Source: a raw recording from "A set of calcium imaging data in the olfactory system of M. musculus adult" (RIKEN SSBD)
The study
The authors use in vivo two-photon GCaMP imaging in adult mice to compare activity during nasal airflow and during odors at several dilutions, in sensory neurons, their axon terminals in glomeruli, and mitral/tufted cells.

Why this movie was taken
It is one trial of an odor series, in a living tracheotomized mouse expressing GCaMP3 (brighter when calcium rises) in olfactory bulb mitral/tufted cells; that these are dendrites in glomeruli is inferred. The odor is eugenol 1:1000 (dilution from the file name), with artificial sniffing about every 0.6 s (inferred). Stimulus times are not recorded; onset near 55 s is inferred from signals in sampled trials of the series. Both panels show the same 509 x 509 µm field. Left: fluorescence. Right: dF/F against the 48-53 s mean (black no change, red to yellow to white increases, blue to cyan decreases). There are 88 frames, 0.429 s apart, a 3-frame running mean, covering 39.9-77.3 s of an 81 s recording. Sniffs are not resolved; flicker or banding may be aliasing. Motion and bleaching are uncorrected.

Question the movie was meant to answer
Does calcium signal change around the odor period, and if so where, when and in which direction?

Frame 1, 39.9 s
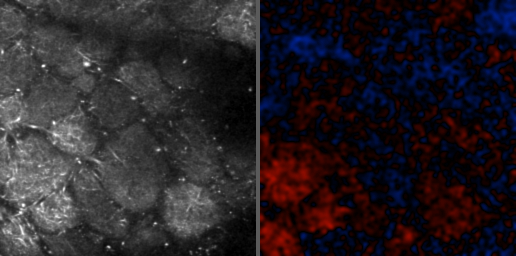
Mitral and tufted cells, the output neurons of the olfactory bulb, each send an apical dendrite into a glomerulus, where it branches into a tuft. There, axons of sensory neurons sharing one odorant receptor release glutamate onto it, while periglomerular and short-axon cells supply inhibition. The rounded, finely textured territories here are probably such tufts, and the bright strands converging between several of them probably dendrites or their branches; the dark lanes are likely vessels or unlabelled tissue. GCaMP3 reports dendritic calcium, which rises with synaptic input and spikes and can fall when tonic activity is suppressed. Because sensory neurons can also respond to airflow, artificial sniffing may keep some glomeruli active without odor. Eugenol will test which glomeruli are driven above that level or pushed below it.

The network is now about 15 s before the inferred odor onset, and its resting activity is uneven. A group of neighbouring glomeruli around the converging strands sits modestly above its later 48-53 s reference level, while a few distant ones sit slightly below theirs. Bleaching alone would not easily produce both signs, so ongoing or airflow-driven activity probably contributes, though aliased sniff rhythm, slow drift or slight focus shifts could too. None of this can be credited to eugenol.

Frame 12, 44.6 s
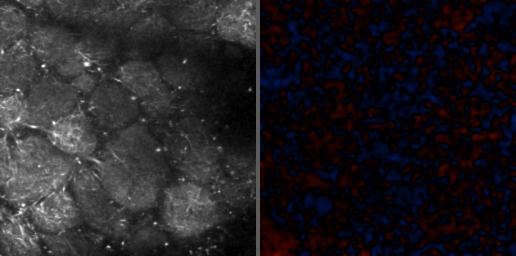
The resting network fluctuates around its reference level, with no sustained response. The large glomerulus beside the converging dendrites loses its raised GCaMP3 signal within about a second, dips slightly below reference near 42.5-42.9 s, and is back close to it now. The glomerulus at the far corner goes the other way, from below reference to briefly above it, before it too settles. The uneven pattern in the first note was therefore momentary, and its reversal within seconds argues against bleaching or slow drift as the main cause.

The large glomerulus's dip follows its outline while neighbouring tissue stays level or slightly raised. That would fit mitral and tufted dendrites in one tuft sharing sensory input and local inhibition, so their calcium rises and falls together. Airflow-driven or spontaneous activity could produce this, but aliased sniffing or small focus shifts remain possible. Before the inferred onset, these swings set the background a eugenol response must exceed.

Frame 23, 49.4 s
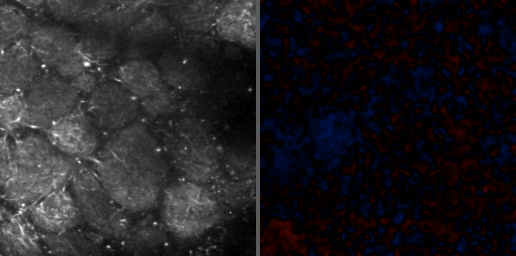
The resting network fluctuates rhythmically, with no sustained response about 5 s before the inferred odor onset. Calcium in the compact glomerulus where the strands converge, in the corner glomerulus and in a tuft lying between them rises and falls by a few percent about every 1.5 s. A 0.6 s sniff sampled every 0.43 s would appear at just that pace, so sensory input at each artificial sniff probably drives these mitral and tufted dendrites. The running mean damps such swings, so the true ones are probably several times larger. The large glomerulus on the far side of the converging strands shows no such rhythm, as expected if only some receptor types respond to airflow; in other rodent work about half of glomeruli did (PMC13116878).

The compact glomerulus rises near 45.5 s together with a small neighbour, and now dips about 5% below reference with part of the large glomerulus beside it. Filament-rich tufts at the field's edge are slightly above reference. Shared sniff timing can explain several tufts moving together, so the single-tuft explanation in the last note is not enough, though coupling through short-axon cells remains possible. The present dip lies inside the reference period and is not odor inhibition.

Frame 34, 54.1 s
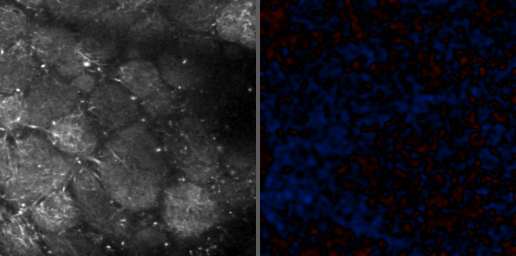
The glomerular network stays in its resting regime, with weak swings and no sustained response up to about a second before the inferred odor onset. The compact glomerulus's dip reverses by 50.2 s into a slight rise shared with the large glomerulus beside it, and is gone by 51.1 s. The filament-rich tufts at the field's edge do the opposite, falling from above reference at 49.4 s to slightly below it at 50.2 s. One uniform brightness change cannot explain that. The two need not be driven in opposition, however: the field is scanned line by line, and the timing of the 1.5 s rhythm shifts steadily from the first-scanned glomeruli to the last, as it would if one sniff drove them all.

By 53.2-53.7 s weak decreases of up to about 6% spread across the field, including dim tissue between glomeruli. This does not look like the sniff rhythm, so shared neuropil signal, a small focus shift or a brief loss of tonic drive may contribute. At 54.1 s the decrease is clearest in the compact, large and elongated glomeruli. It is no stronger than earlier dips and cannot yet be called eugenol-evoked suppression; whether it deepens or persists will be the test.

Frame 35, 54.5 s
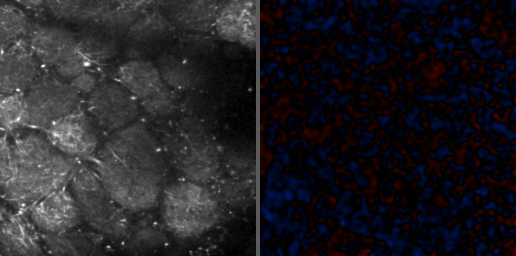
The mitral/tufted network is still at rest, and the weak decrease of the last note is fading rather than deepening, which argues against it being the start of eugenol-evoked suppression. Around the compact glomerulus the GCaMP3 signal is back near reference, with a faint rise where a bright strand enters it. The large glomerulus recovers less: its far part, away from the compact one, stays slightly low.

Calcium in neighbouring tufts therefore does not recover evenly. Each glomerulus receives its own receptor-specific input and has its own periglomerular inhibition, so tonic drive could probably return to one before another. The residual dip is weak evidence, though, because the running mean shares raw frames between successive images, and aliased sniffing could also leave such a patch.

No glomerulus has filled with a coherent increase, so at about half a second before the inferred onset there is no recognizable odor response.

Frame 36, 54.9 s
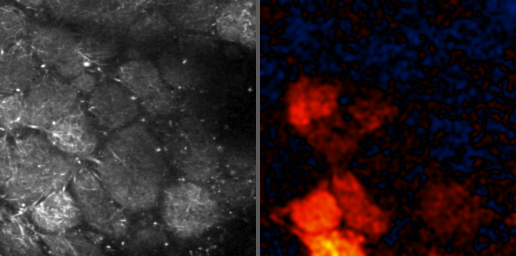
Mitral and tufted dendrites in a subset of glomeruli now take up calcium together, the first response that clearly exceeds the resting swings and probably the start of the eugenol response. Within one frame interval GCaMP3 rises by about 45% in a tuft at the field's edge, 36% in its densely branched neighbour, and nearly 20% in the dim, elongated glomerulus and in the broad one beyond the compact glomerulus. The compact and round glomeruli rise weakly. The increases follow glomerular outlines, so a focus shift or brightness change is unlikely. Sensory neurons whose receptors bind eugenol probably release glutamate onto these tufts, with local inhibition helping set each response's strength.

The glomeruli that lead are not necessarily the most sensitive. All lie in the part of the field scanned later in each frame, and the broad one has risen mainly in its later-scanned part, so eugenol's effect probably began mid-scan. In a second trial of this field the broad glomerulus is still at reference now. Both large glomeruli near the converging dendrites are also scanned late yet stay near reference, so their delay is real. The running mean can place the rise up to one frame too early. Weak decreases across distant, dim tissue are too diffuse to call inhibition.

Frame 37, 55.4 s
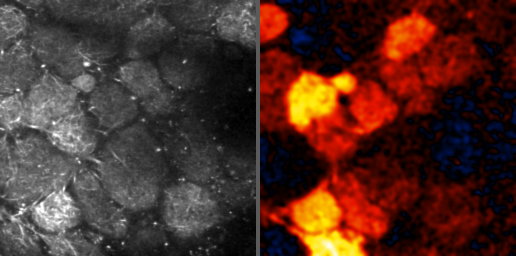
The eugenol-linked response now appears in many more glomeruli, so mitral and tufted calcium forms a patchy map. The edge tuft reaches about 87% above reference, the broad glomerulus 76% and the densely branched one 70%. A small glomerulus beside the broad one goes from reference to 68% within one frame interval. The oval glomerulus, far from the converging strands, joins at about 40%, its neighbours more weakly, and the corner glomerulus only just rises. The compact glomerulus reaches about 23%. Of the two large glomeruli, one stays at reference and the other rises faintly.

The graded strengths probably reflect how well each receptor binds eugenol, shaped by local inhibition. Most of the apparent recruitment order, however, follows the scan: the newcomers lie where each frame is scanned first, so an onset in mid-scan would reach them one frame late. The small glomerulus's lag behind its broad neighbour is probably largely of this kind, because the part of the broad one scanned at the same moment had also barely risen. The large and compact glomeruli are different. They are scanned late and still climb slowly, so weaker input or slower escape from inhibition is plausible there. Decreases remain weak, so suppression is not established.

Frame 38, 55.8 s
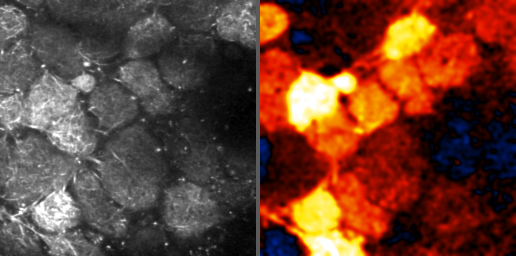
The eugenol-linked response is filling in, and glomeruli now differ in how fast calcium builds. In the edge tuft, the densely branched glomerulus and the oval one, GCaMP3 gains similar amounts in successive images, about 30-45% each. A three-frame running mean would draw just such a ramp from an abrupt step, so these mitral and tufted dendrites probably reached nearly their full level within a single raw frame. That suggests strong sensory input from the first sniffs rather than slow summation across them. The broad glomerulus and its small neighbour rise highest, to around 140%.

The far large glomerulus builds more slowly, to 17% now, and its partner only begins to rise. Their input may be weak, may grow over several sniffs, or may be held back by inhibition; out-of-focus signal from neighbours could add a little. Tufts next to the oval glomerulus become clear responders with sharp borders. Thin processes leaving the oval and compact glomeruli rise too, probably dendrites carrying the signal beyond the tufts.

Two places fall by about 8% instead: a filament-rich patch beside the edge tuft, and a narrow strip at the field's edge bordering the weaker large glomerulus. Both are candidates for suppression, but they must persist.

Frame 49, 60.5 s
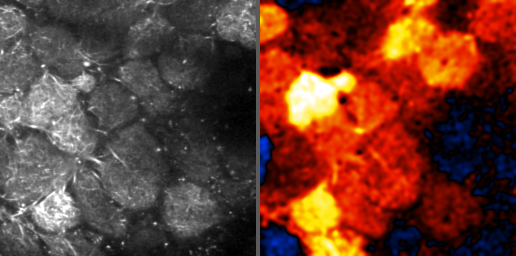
The eugenol-linked response passes from recruitment to a patterned plateau, with each glomerulus keeping its own time course. The large glomerulus on the far side of the converging dendrites fills to its outline by 56.7 s, over a second after the leaders, so its weak rise was a genuine late response; its partner stays near 15%. The oval glomerulus peaks around 57.5 s near 135% and has halved by now. Its neighbour peaks at about the same time, near 65%, but loses only a quarter. The tuft between the oval and broad glomeruli peaks earliest, at 56.2 s, and has dropped to about a third of that. The edge tuft falls by about 40% and the densely branched one by about a quarter; display saturation hides the broad one's true peak.

Such different decays argue against bleaching or a shared odor fade alone. Receptor adaptation and inhibition, including presynaptic inhibition of sensory terminals, probably act unequally; in other mice, glutamate input to these dendrites itself adapts differently between glomeruli (PMC8059884).

The dip beside the edge tuft persists at about 12% below reference, and the strip bordering the weak large glomerulus holds about 15% below. Lateral inhibition or reduced sensory input could explain either, while drift remains possible.

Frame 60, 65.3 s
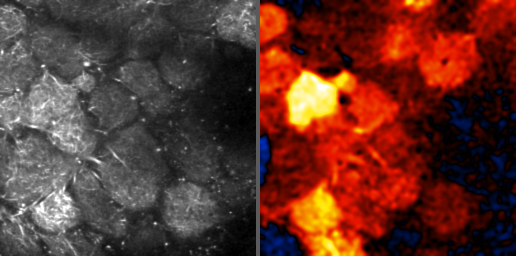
The eugenol-linked response declines without collapsing, and each glomerulus still follows its own course. The oval glomerulus falls fastest, from among the strongest responders to about 30% above reference, while its slow-decaying neighbour declines more gently. The broad glomerulus leaves display saturation across most of its area but remains the strongest, and the densely branched one wanes slowly. The dim glomerulus next to the broad one scarcely changes, and strands among the converging dendrites stay raised.

GCaMP3's half-decay after a brief spike train was about 0.2 s in cortical slices (PMC3465963), so elevation lasting ten seconds probably needs continuing drive, from odor still present or clearing slowly, perhaps prolonged by recurrent excitation within tufts. Unequal decline fits receptor-specific adaptation and inhibition, but without a recorded offset it cannot be separated from odor washout.

The decreases beside the edge tuft and at the border of the weak large glomerulus persist, whereas those in distant dim tissue fragment. Only the former remain plausible suppression, though drift could also hold them low.

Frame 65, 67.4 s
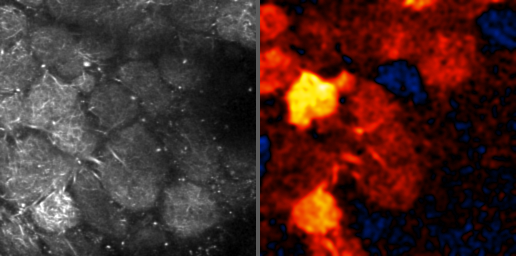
The mitral/tufted network leaves its slow decline and shuts down rapidly, probably because eugenol has been withdrawn and sensory glutamate release is falling. Calcium in most glomeruli holds nearly steady until 66.6 s, then drops together by 67.4 s. The edge tuft and elongated glomerulus fall a frame sooner, at 67.0 s, which their later place in each scan probably explains. Such synchrony suggests lost common input more than separate adaptation. The broad and densely branched glomeruli remain clearly raised, perhaps through lingering odor.

The tuft between the oval and broad glomeruli and the corner glomerulus already undershoot reference within their outlines, and part of the elongated glomerulus does too. All had responded, so this could be post-odor suppression: outlasting periglomerular inhibition, or adapted sensory neurons that no longer follow airflow. Their sharp borders make a simple focus shift unlikely.

Both persistent dips shrink at the same moment. The one beside the edge tuft returns to reference, and the strip bordering the weak large glomerulus goes from about 12% to 5% below. Drift would not reverse on cue, so both probably followed the odor response. Released lateral inhibition could do this, but in other mice suppressed mitral/tufted calcium nearly always came with reduced glutamate input (PMC8059884).

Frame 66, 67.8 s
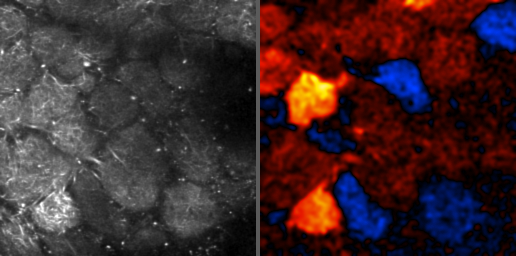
The network's shutdown is turning into an undershoot that differs between glomeruli. Mitral and tufted calcium in the tuft between the oval and broad glomeruli, and in the corner glomerulus, falls to almost 20% below reference. The elongated glomerulus, only partly low one frame earlier, now fills with decrease to its outline. The round glomerulus beyond the far large one joins more weakly, as does part of the compact glomerulus. Loss of eugenol drive alone should return a tuft to reference, not below it. Tonic or airflow-driven activity is probably suppressed too, by outlasting inhibition or by adapted sensory neurons.

The far large glomerulus and its strands only sink close to reference, and the broad and densely branched glomeruli wane but stay raised. Tissue between the dips remains near or slightly above reference, which argues against bleaching or uniform darkening. The strip bordering the weak large glomerulus moves the other way, from its long decrease to about 5% above reference. That opposite change at the shutdown supports real suppression there during eugenol, now released. Aliased sniffing could exaggerate the undershoots' depth, so persistence is the test.

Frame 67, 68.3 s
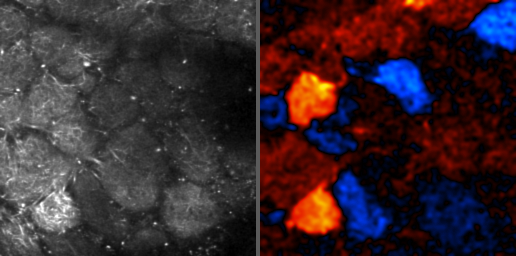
Post-odor suppression deepens in some glomeruli but not in all. Mitral and tufted calcium falls to about 30% below reference in the tuft between the oval and broad glomeruli and in the corner glomerulus. It falls too in thin processes running from that tuft toward the broad glomerulus, perhaps dendrites of the same cells. The elongated glomerulus changes little, and the round one drifts back toward reference, so its weaker undershoot may have been only a resting-size swing.

The compact glomerulus stays partly low, with a second low patch growing beside the broad one. The broad glomerulus loses about a fifth of its remaining rise and its small neighbour falls almost to reference, while the densely branched one holds its raised calcium. Much surrounding tissue also sinks toward reference, so fading shared signal probably adds to the fall, but the deepest losses keep sharp glomerular borders. That fits unequal outlasting inhibition or sensory adaptation.

The strip bordering the weak large glomerulus keeps climbing, to about 13% above reference, so its release overshoots. The running mean shares raw frames across these moments, so persistence is still only weakly tested.

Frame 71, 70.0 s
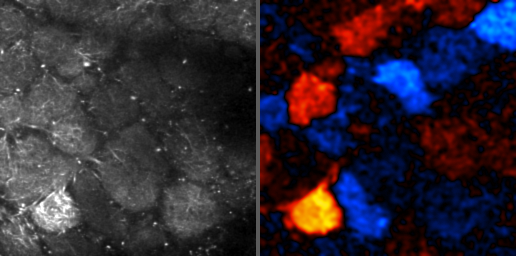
The network no longer decays together: post-odor suppression holds in some glomeruli while one regains activity. Mitral and tufted calcium stays about 30% below reference in the tuft between the oval and broad glomeruli and in the corner glomerulus, and nearly 20% below in the elongated one. Because the running-mean images at 68.3 and 70.0 s share no raw frames, their undershoot now passes the persistence test. The oval glomerulus's slow-decaying neighbour joins weakly from 68.7 s, reaching about 11% below, whereas the oval one only returns to reference. The compact glomerulus stays partly low. Outlasting periglomerular inhibition or adapted sensory terminals could sustain this.

The broad glomerulus declines steadily, as expected for fading drive, yet the densely branched one climbs again, from about 50% to nearly 70%, within its outline and along a strand at its margin. Eugenol washout alone does not predict that rise. A similar one occurs in a second trial of this field, so release from inhibition or renewed airflow-driven input is more likely than chance sampling of the sniff. A dim territory beside the oval glomerulus also stays raised, and the strip bordering the weak large one holds its overshoot. The large glomeruli near the converging dendrites settle near reference.

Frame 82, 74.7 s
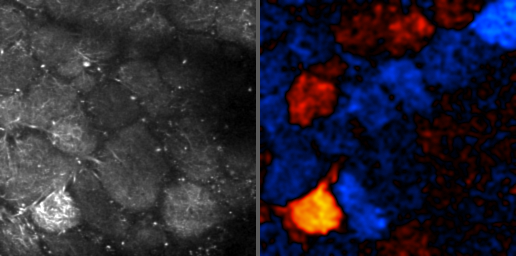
The network is now recovering unevenly rather than deepening its suppression. Mitral and tufted calcium in the tuft between the oval and broad glomeruli climbs from about 30% to 15% below reference by 73.9 s. The elongated glomerulus recovers less, the corner one stays near 28% below, and the round one returns to reference. Bleaching cannot explain a tuft that recovers. In the corner and between-tuft glomeruli, which carried the strongest 1.5 s sniff rhythm at rest, that rhythm is much weaker from 69 to 73 s. This favours lost airflow-driven activity, through adapted sensory neurons or inhibition. The elongated glomerulus had little rhythm at rest, so this may not explain every undershoot.

The oval glomerulus, at reference until 72 s, rises within its outline to about 12%, while its slow-decaying neighbour stays about 10% below. The broad glomerulus still wanes slowly. The densely branched one stops climbing but keeps about 60%, with its marginal strand raised. That far outlasts GCaMP3's decay, so lingering eugenol or renewed input is plausible.

The weak large glomerulus and tissue on both sides of the broad one sink about 10% below reference, where slow drift, bleaching or lost tonic drive could contribute.

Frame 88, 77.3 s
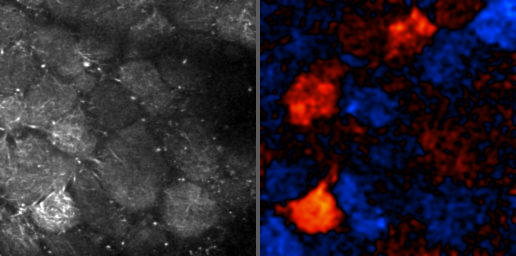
The network is still returning unevenly toward its resting regime about ten seconds after the shutdown. Mitral and tufted calcium in the densely branched glomerulus finally wanes more clearly, to about 40%, as expected if lingering eugenol drive is fading. The tuft between the oval and broad glomeruli reaches reference by 77.3 s. The elongated glomerulus, the dim one beside the broad one and the oval's slow-decaying neighbour stay about 10% low, and the corner one lifts only to about 18% below. In the corner and between-tuft glomeruli the 1.5 s sniff rhythm strengthens again as their calcium recovers, which supports returning airflow-driven input.

The oval glomerulus keeps brightening within its outline, to about 18%. Growing since 73 s, this no longer looks like a brief resting swing. Release from inhibition or returning input could explain it, though slow drift cannot be excluded.

At 77.3 s the broad glomerulus rises by several percent, while the filament-rich patch beside the edge tuft falls to about 15% below reference and the round glomerulus dips. These changes resemble sniff-rhythm swings caught at different scan times, and the movie ends before persistence can be tested. Eugenol's probable effect is therefore a glomerulus-specific increase, then selective suppression still incompletely reversed.

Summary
Mitral and tufted dendrites collect sensory glutamate in glomeruli, where periglomerular and short-axon cells shape it by inhibition; GCaMP3 reports the dendritic calcium. From 39.9 to 54.5 s the network swung weakly about reference. In some glomeruli the swings recurred every 1.5 s, as a 0.6 s sniff would appear at this frame rate, so airflow probably drives them. At 54.9 s a subset of glomeruli rose together and by 55.8 s many had joined, several in near-steps; much of that order follows the line-by-line scan. The far large glomerulus was truly slower, filling by 56.7 s. At 60.5 s a graded map was present, with glomeruli declining at different rates, as unequal receptor drive, adaptation and inhibition would predict. Most then fell together between 66.6 and 67.4 s, probably because odor was withdrawn. Several former responders sank below reference within sharp borders by 67.8 s, while the broad and densely branched glomeruli stayed raised. At 77.3 s the corner glomerulus was still about 18% low and the densely branched one the most raised.

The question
Yes: calcium changes around the inferred odor period, in glomerulus-specific patterns. Increases begin near 55 s (54.9 s, perhaps up to a frame later because of the running mean) and dominate at 60.5 s, far exceeding the resting swings. Decreases are clearest afterward, about 30% in the corner glomerulus and the tuft between the oval and broad ones and nearly 20% in the elongated one (70.0 s). One strip bordering the weak large glomerulus probably is suppressed during odor: it holds about 15% low, then reverses at the shutdown to about 15% high, and does similarly in a second trial. The dip beside the edge tuft is less certain, because in that trial the patch first rose slightly. The second trial reproduces the main map and undershoots, but not the resting pattern. Stimulus times are unrecorded, onset was inferred from such signals, and no blank was available, so timing and cause are only partly answered.

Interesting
1. Post-odor undershoot is selective. It is deepest in the corner and between-tuft glomeruli, which carried the strongest resting sniff rhythm, and that rhythm weakens with the undershoot and strengthens as they recover. Adapted sensory neurons or outlasting inhibition could remove airflow-driven activity. I am confident of the undershoot, moderately of the link to airflow; the elongated glomerulus, with little rhythm, does not fit. Blank trials, sniffing pauses and imaging sensory terminals, with and without GABA-B blockade, could separate these.

2. The densely branched glomerulus climbs again near 70 s and remains raised at 77.3 s, in both trials, far beyond GCaMP3's half-decay of about 0.2 s in slices (PMC3465963). High-affinity receptors following residual eugenol, or recurrent excitation, could sustain it. Longer recordings, a dilution series and measured odor concentration would test this.

3. Suppression during odor need not be lateral inhibition: in other mice, suppressed mitral/tufted calcium nearly always came with reduced glutamate input (PMC8059884). Imaging glutamate at the bordering strip, which lies at the field's edge here, would tell which applies. My confidence in the cause is low.

